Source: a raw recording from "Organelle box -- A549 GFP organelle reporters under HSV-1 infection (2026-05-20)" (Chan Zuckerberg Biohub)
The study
Live A549 human lung adenocarcinoma cells, each well carrying one of eight GFP-tagged organelle markers, are filmed uninfected or with mCherry-tagged herpes simplex virus 1 (HSV-1), to build a collection of organelle images over time.

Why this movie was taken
It is one of 16 fields from well C2 (MAP4 marker, virus at MOI 3); 9 fields of well D2 are the uninfected control. It was not chosen for what it shows. Top left: GFP-tagged MAP4, a marker for microtubules (maximum projection, which may not span the cells' whole depth). Top right: label-free phase reconstructed from brightfield, one plane. Bottom left: the virus's mCherry, which fills infected cells, one plane. Bottom right: Hoechst (DNA), one plane. Spinning-disk confocal; 8 frames, at 0, 3, 6, 9, 12, 15, 18 and 21 h after virus was added; 0.349 µm per pixel. Cells can move, divide or detach unseen between frames. Fluorescence is shown with gamma 0.7 at fixed contrast, and the brightest parts can saturate. Bleaching, drift and focus are not corrected. Fields of one well may overlap and are not independent replicates.

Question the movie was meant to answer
Do the microtubule marker, cell shape, nuclear DNA stain and viral mCherry signal change over 21 h after virus is added, and if so when and in which cells?

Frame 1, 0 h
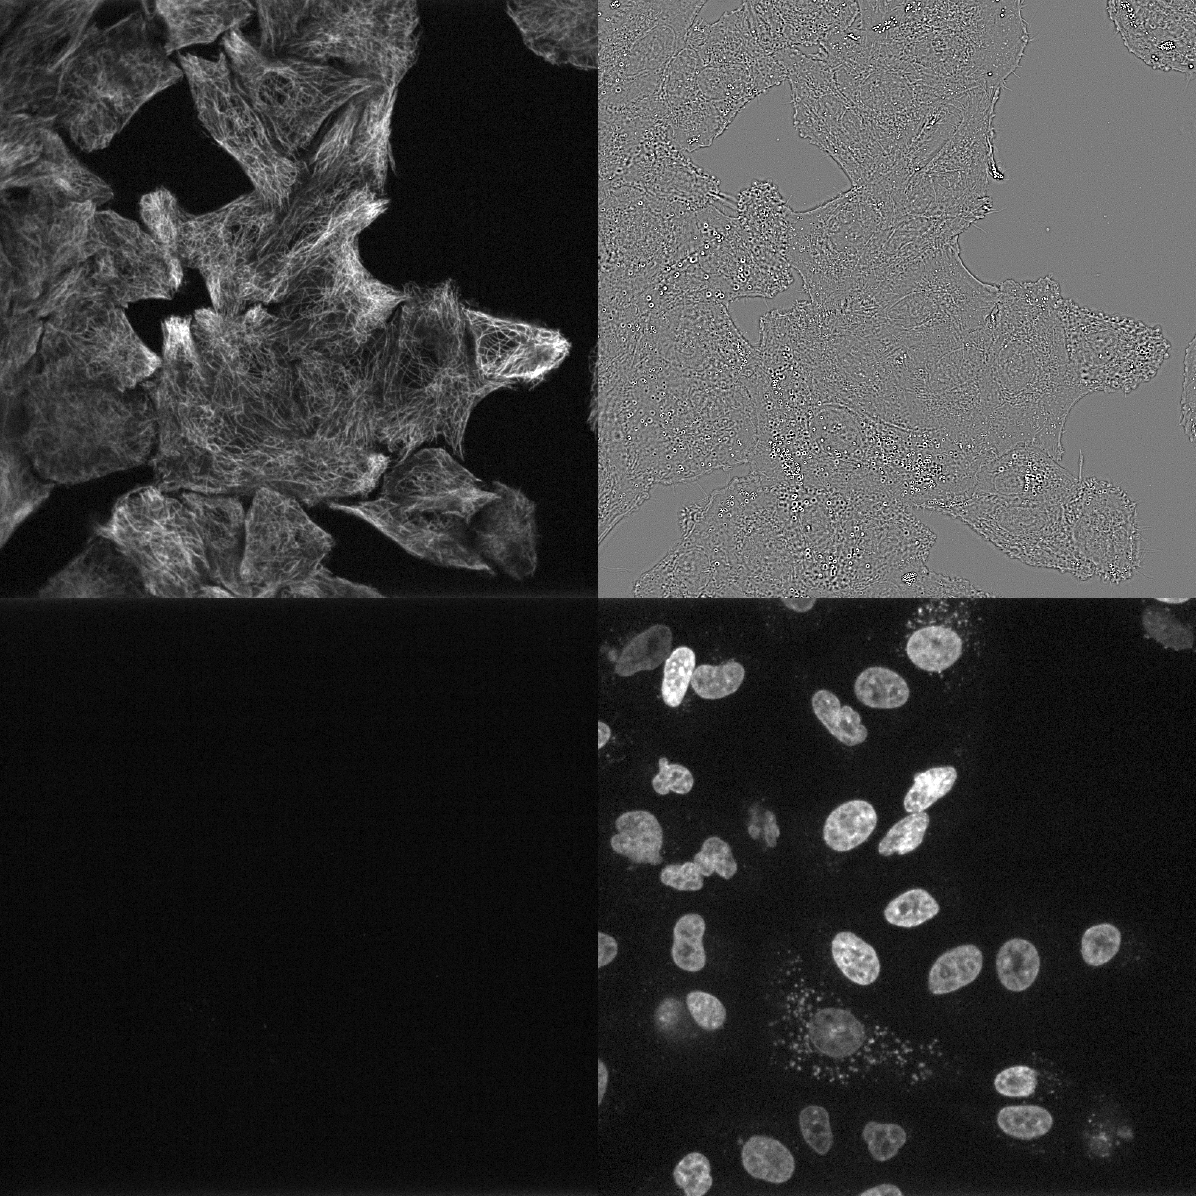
These A549 lung carcinoma cells are spread as a flat, patchy epithelial sheet, held in shape by actin, adhesions and a microtubule network that also carries organelles to and from the nucleus. MAP4 binds along the microtubule lattice and stabilises it, so its GFP tag shows polymerised tracks. From other work, incoming HSV-1 capsids ride dynein along such tracks to the nuclear pores; the viral genome is then transcribed and replicated in the nucleus, displacing host chromatin, and late in infection microtubules are often reorganised as cells round up. The experiment asks when, and in which cells, these changes appear, with mCherry reporting viral gene expression.

At 0 h the cells look uninfected. No cell shows mCherry above background, as expected before viral protein has been made, though this cannot show whether virions have attached or entered. Microtubules run as long, fine filaments through flat cells, gathering into brighter bundles at free edges; one cell at the sheet's margin has especially thick bundles, probably reflecting its shape or higher MAP4-GFP expression. Most nuclei are smooth ovals with textured chromatin, and several are lobed, so irregular nuclei predate any viral effect. Two cells have many Hoechst-positive cytoplasmic specks, one in the lower middle of the sheet and one near its upper edge, perhaps dye trapped in lysosomes or ingested DNA.

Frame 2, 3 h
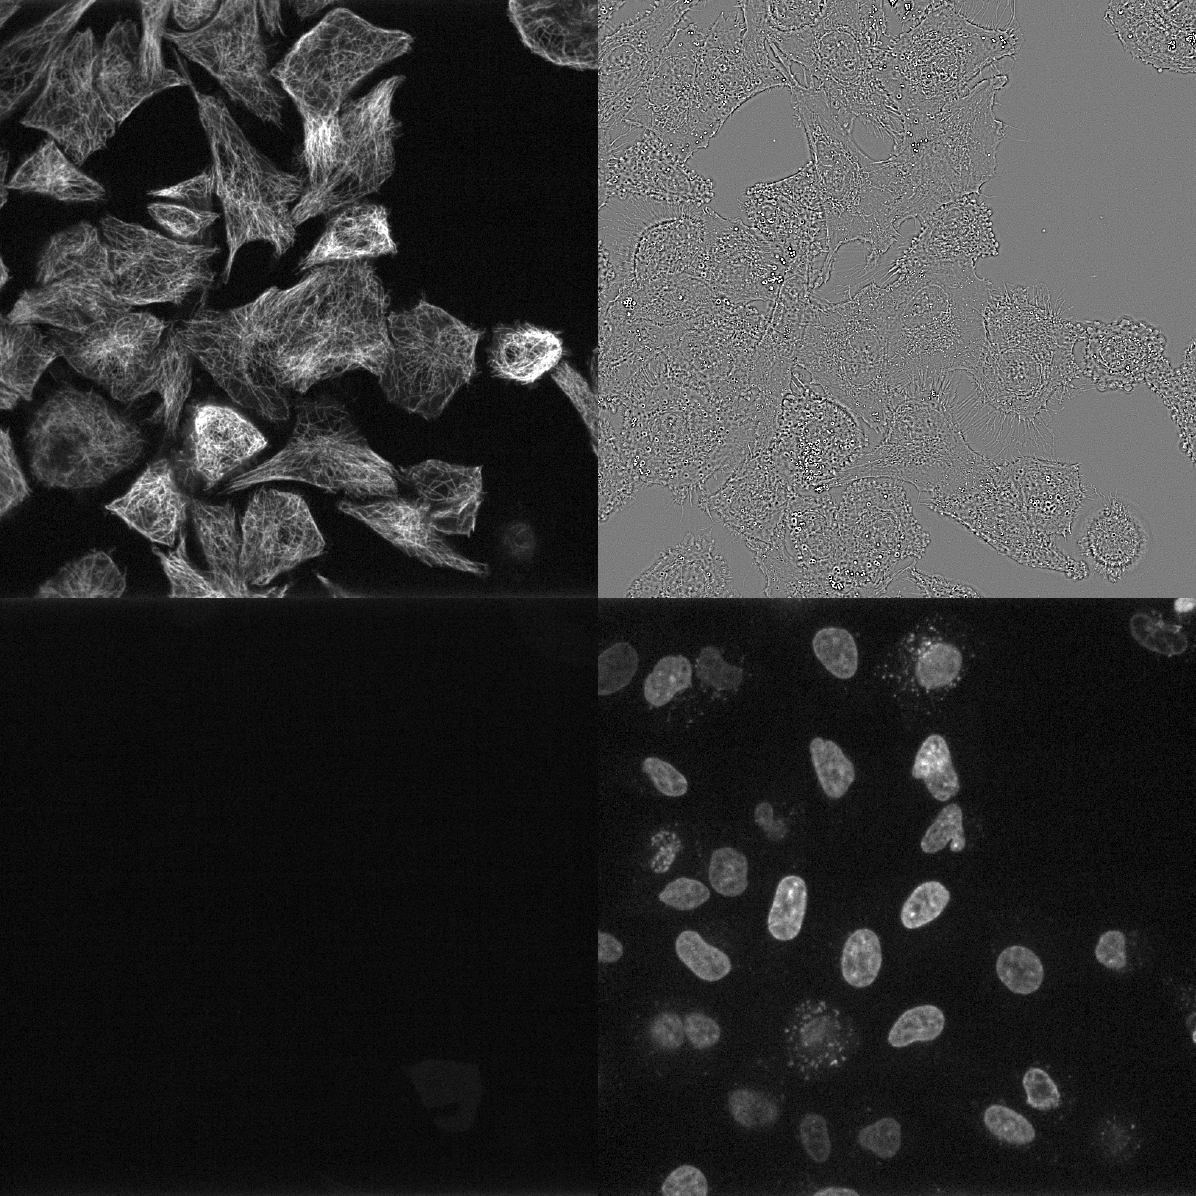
The sheet is contracting into separate cells, and the first viral gene expression is appearing. Many cells have drawn in, leaving MAP4-poor gaps where neighbours' microtubule arrays met at 0 h, while fine retraction fibres still tether some edges to the substrate. Microtubules remain polymerised; in compact cells they form dense cages around the nucleus, as in the margin cell that had thick bundles. The lower speck-filled cell has also contracted, packing its specks around a dim nucleus, and a weakly labelled cell at the sheet's lower right margin has rounded up.

One cell, low in the sheet, shows clear though faint mCherry; two others, cut by the top of the field, are barely above background. The clear one's nucleus has a brighter Hoechst rim and darker centre, which could reflect chromatin pushed outward by viral replication, although it looked partly like this at 0 h. Most contracting cells lack detectable mCherry, so shape change precedes reporter detection. Sheets in the uninfected well did not contract over the same 3 h, which favours an effect of the virus or its inoculum over general culture stress, though one control well cannot exclude a handling difference.

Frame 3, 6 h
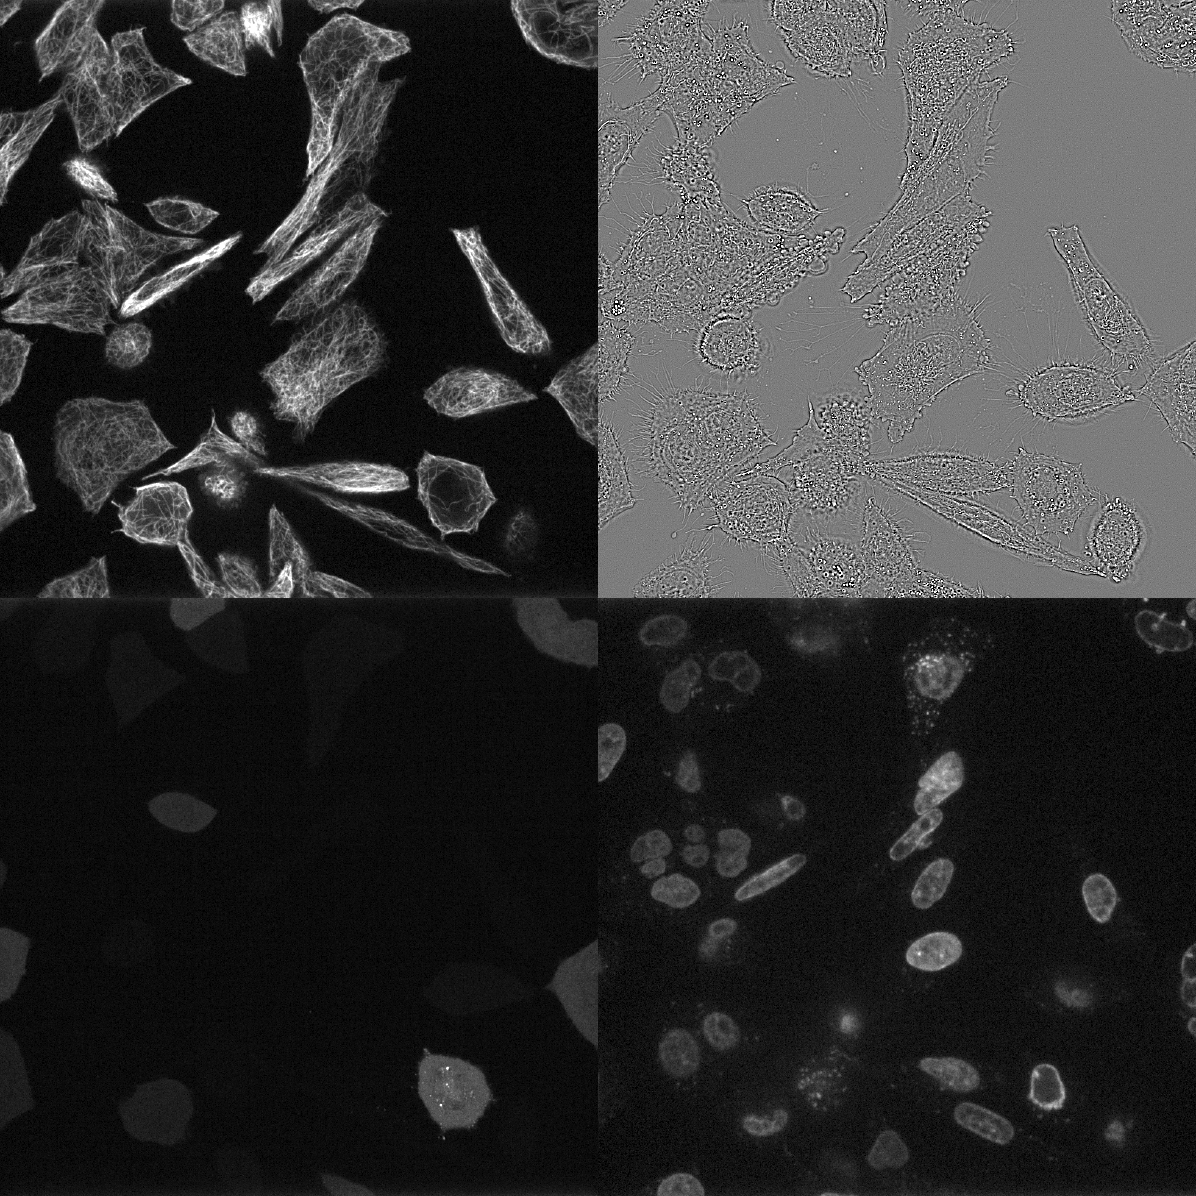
Viral gene expression now reaches roughly half the cells, most of them barely above background, while the sheet keeps breaking into separate, narrow ones. The cell that was faintly mCherry-positive at 3 h is now the brightest, with small mCherry puncta of unknown identity. Its Hoechst signal is now a sharp rim around a dark interior, strengthening the earlier suggestion that viral replication compartments are pushing host chromatin to the nuclear edge; in Vero cells these compartments coalesce from about 4 h (PMC6832731). Its microtubules form a peripheral frame around a sparse centre, probably because the centrosomal array is being lost or displaced, a change reported in other HSV-1-infected cells (PMC5850386). Several dimmer mCherry-positive cells also have edge-weighted microtubules, although their nuclei are less altered.

Other cells have become spindles packed with parallel microtubule bundles, some around elongated nuclei, and several lack detectable mCherry. Many edges bear blebs, including in mCherry-negative cells. A few cells have rounded up, and the lower speck-filled cell has shrunk further. Contraction therefore does not track mCherry cell by cell. Uninfected sheets are still closed and spreading at 6 h, so infection not yet visible to the reporter, or lost neighbour contacts, explain it better than culture stress.

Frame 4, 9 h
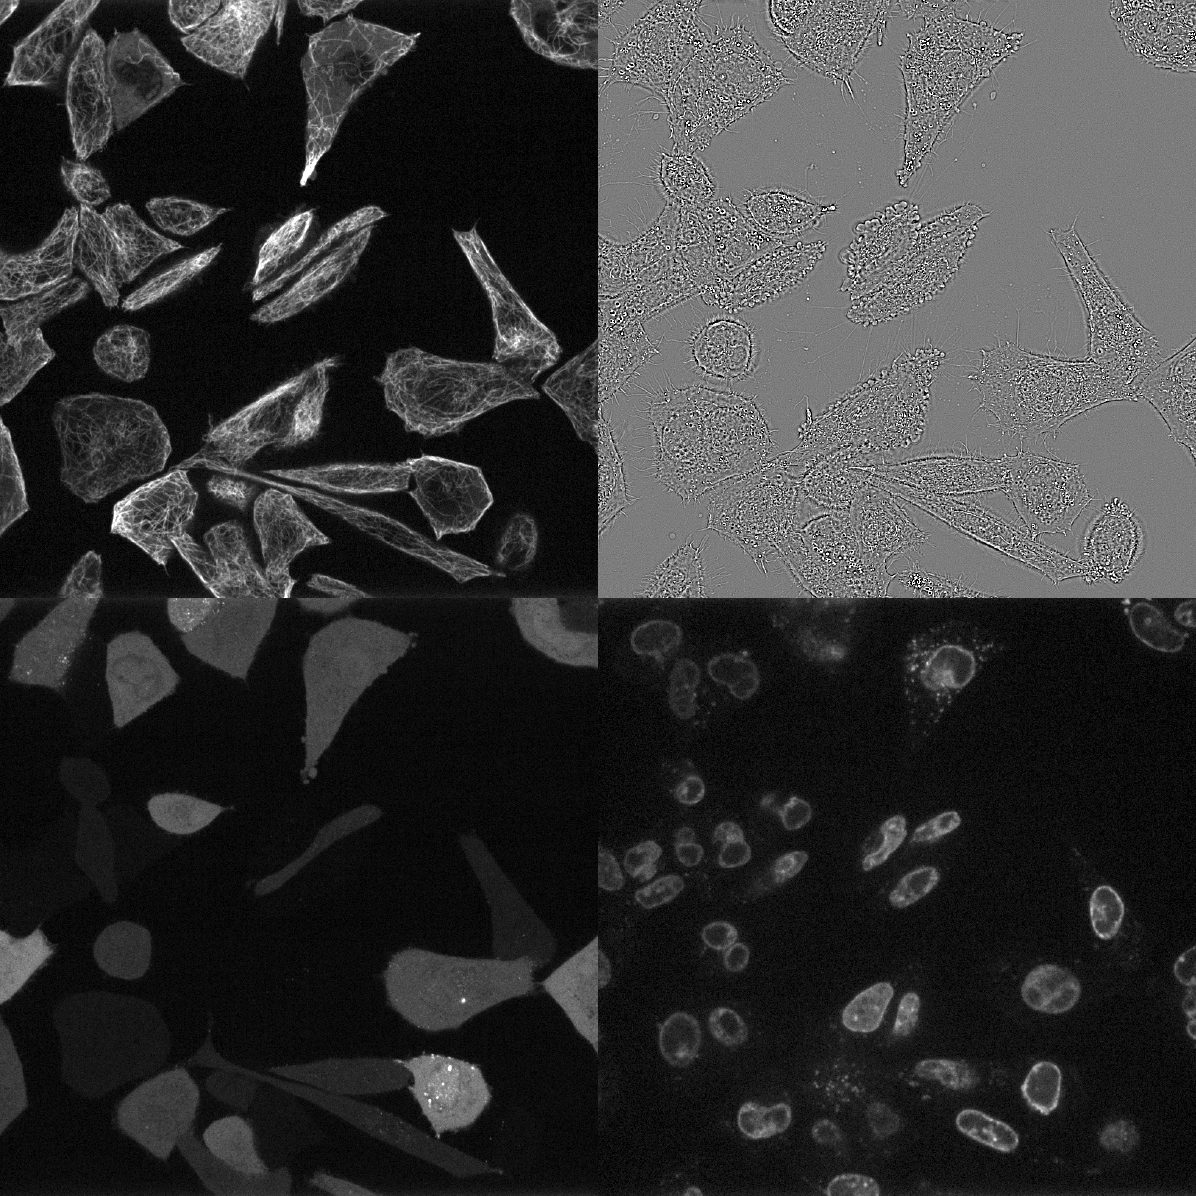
Viral gene expression has now spread to most cells, about 26 of 33 nuclei, although its level varies widely, probably because cells received different viral doses or began expression at different times. Spindles that lacked mCherry at 6 h are now dimly positive, so some earlier shape change did precede detectable reporter. A large unlabelled cell still narrows, however, and now lies against a second unlabelled cell, both edged with blebs, while an mCherry-positive neighbour spreads, so infection and contraction remain imperfectly linked.

Host chromatin is thinning inside many nuclei and gathering at their rims. One enlarged, mCherry-positive nucleus has dark domains separated by a Hoechst-rich band, as expected if expanding replication compartments displace DNA. The speck-bearing cell near the sheet's upper edge, only faintly positive at 6 h, has brightened and gained a similar rim.

Its microtubules are now sparse against diffuse MAP4, as in another positive cell toward the upper left, suggesting partial depolymerisation or MAP4 release; in Vero cells the viral protein ICP0 dismantles microtubules once it reaches the cytoplasm (PMC2882321). Elsewhere, dense bundles have loosened into visible filaments, so the network is remodelling rather than collapsing. The brightest infected cell keeps its peripheral frame and has gained mCherry puncta.

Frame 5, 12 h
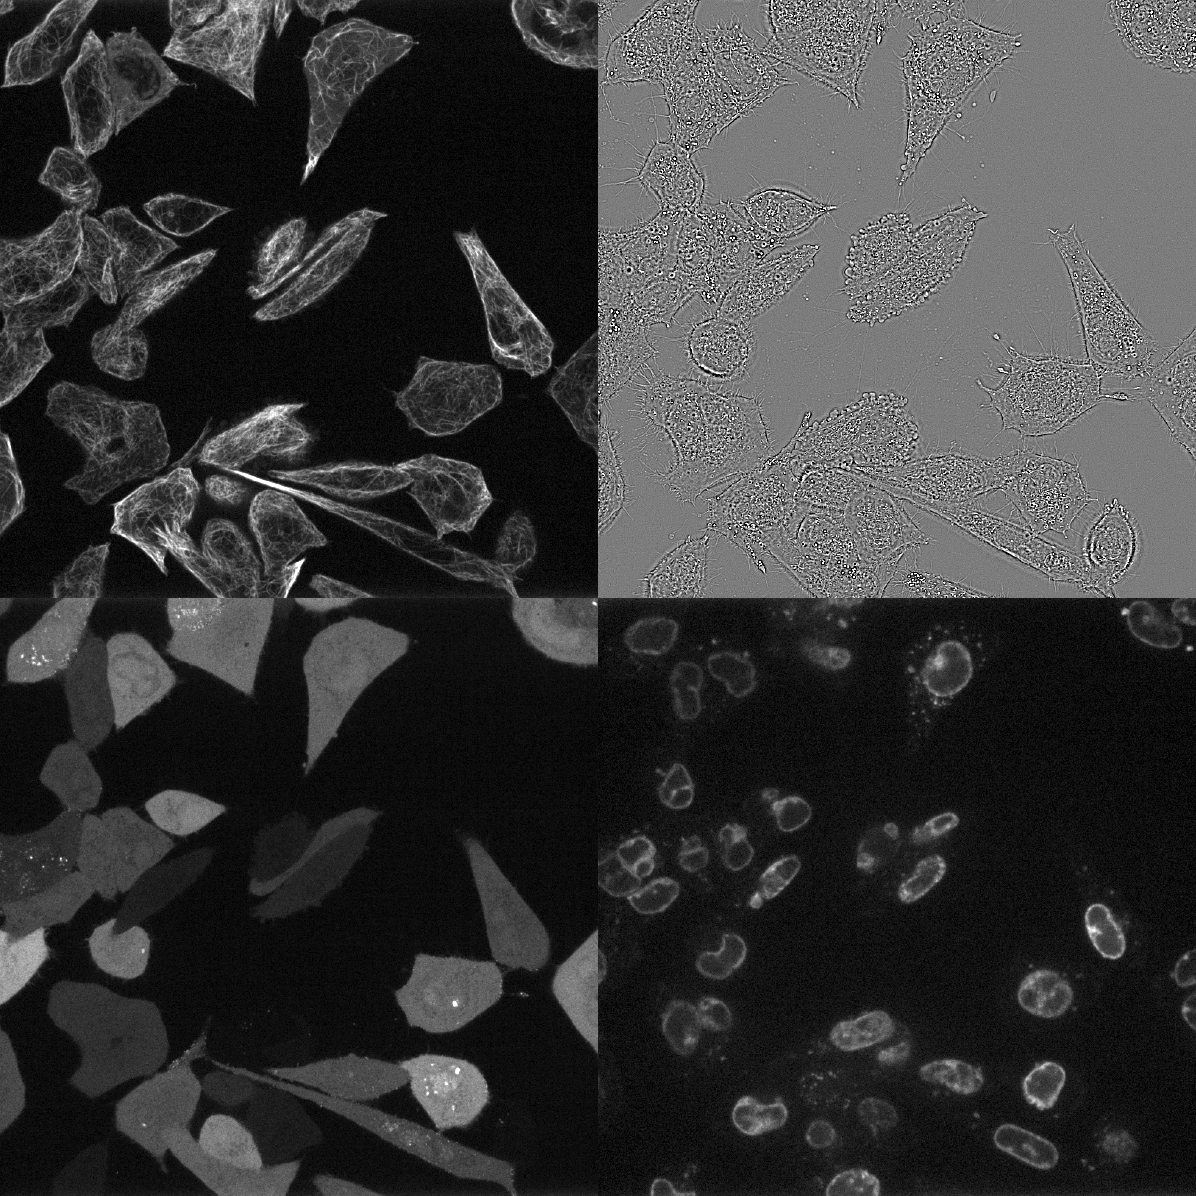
Viral gene expression is now rising in nearly every cell: cells already positive have brightened, including the left-hand cluster, which was only just above background at 9 h. The two outer cells of the central spindle group and a thin spindle beside the left cluster, still negative at 9 h, are now dimly positive. Puncta have appeared or increased in several cells; they may be protein aggregates, endosomes or lysosomes.

Host chromatin remodelling continues. The nucleus previously split by a Hoechst-rich band now has several dark domains between chromatin patches, probably as replication compartments enlarge or merge, and its cell has withdrawn a broad extension. The large cell and the neighbour overlapping it, with at most a trace of mCherry, keep contracting and blebbing, and the larger nucleus has become patchier, so they may be infected below clear detection or stressed.

Microtubules persist as cells change shape. The long spindle's process has thinned around a tight bundle while its nucleus shifted away from it. In the upper speck-bearing cell curved filaments remain, but they have dimmed more than the haze between them, consistent with continued microtubule loss or MAP4 release there; the hazy cell toward the upper left remains diffuse.

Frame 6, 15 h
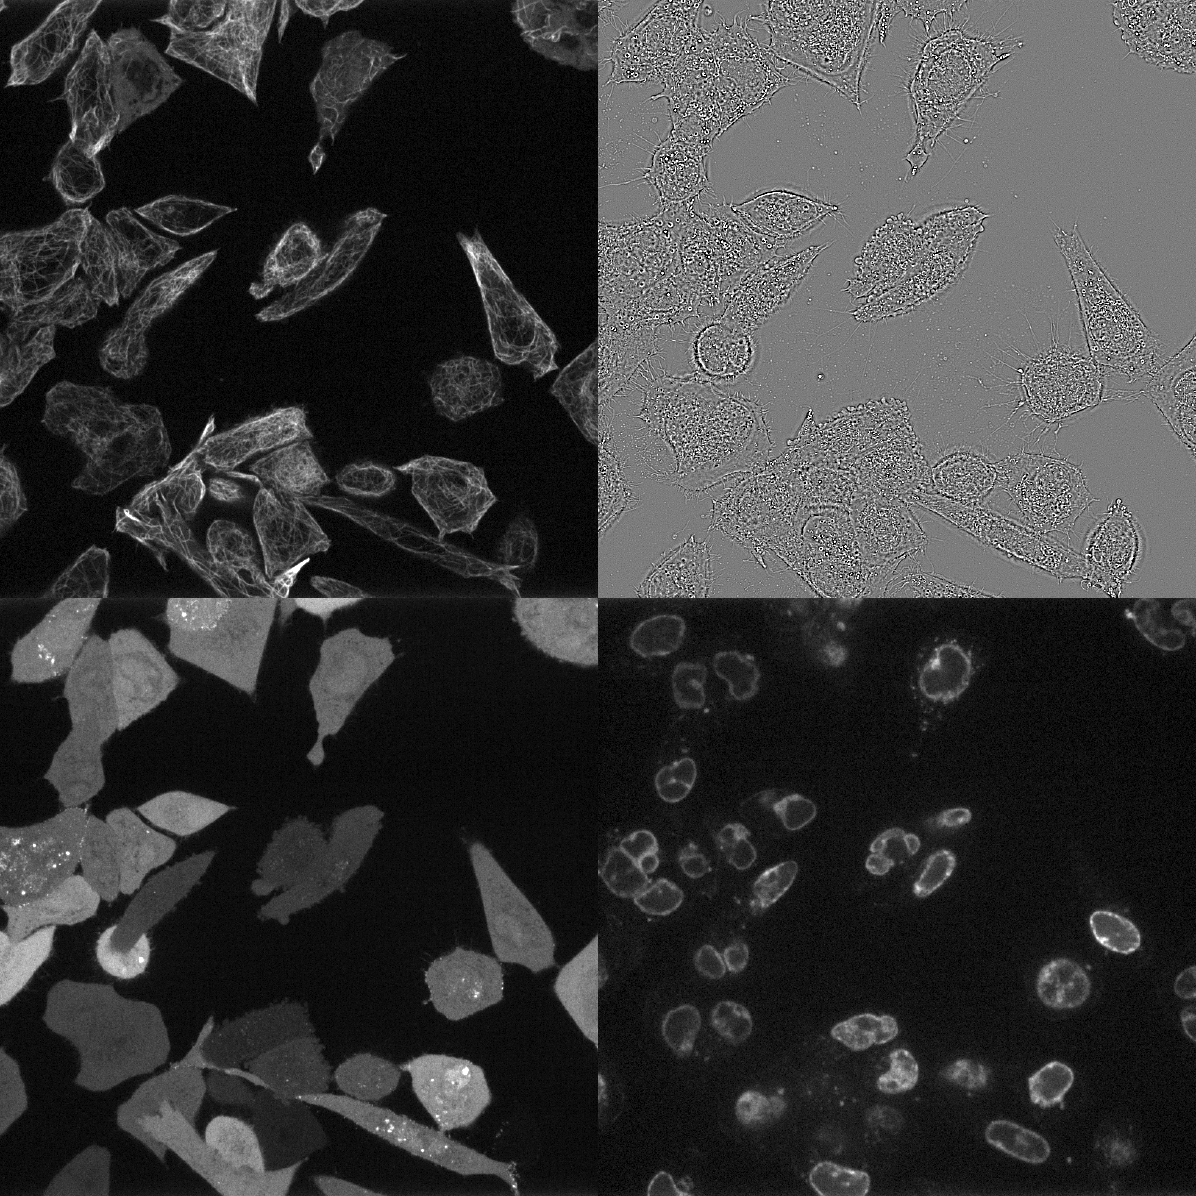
Late infection is now reshaping cells as viral protein accumulates: several retract or round up while keeping polymerised microtubules. The large cell and its overlapping neighbour, with at most a trace of mCherry at 12 h, are now both dimly positive and separable by level, favouring infection below detection as the earlier explanation, though not excluding stress. The right-hand cell has pulled in from about 820 to 570 µm², into a disc ringed by retraction fibres, with more mCherry puncta and a fine, curved MAP4 network. One lower spindle has become a compact oval, and its long neighbour has lost most of the tight microtubule bundle in its trailing process.

The upper speck-bearing cell has drawn its tail into a beaded tip. Its MAP4 is hazier still and its chromatin rim more broken, consistent with continuing microtubule loss there.

Dim cells are catching up with bright ones. In the central group the outer cells have risen toward the level of the bright strip, the left one to about two-thirds of it, so the strip stands out less; it has not vanished. Two upper-left cells also look continuous in mCherry. Some HSV-1 strains fuse cells, but overlap and converging expression explain these patterns without it.

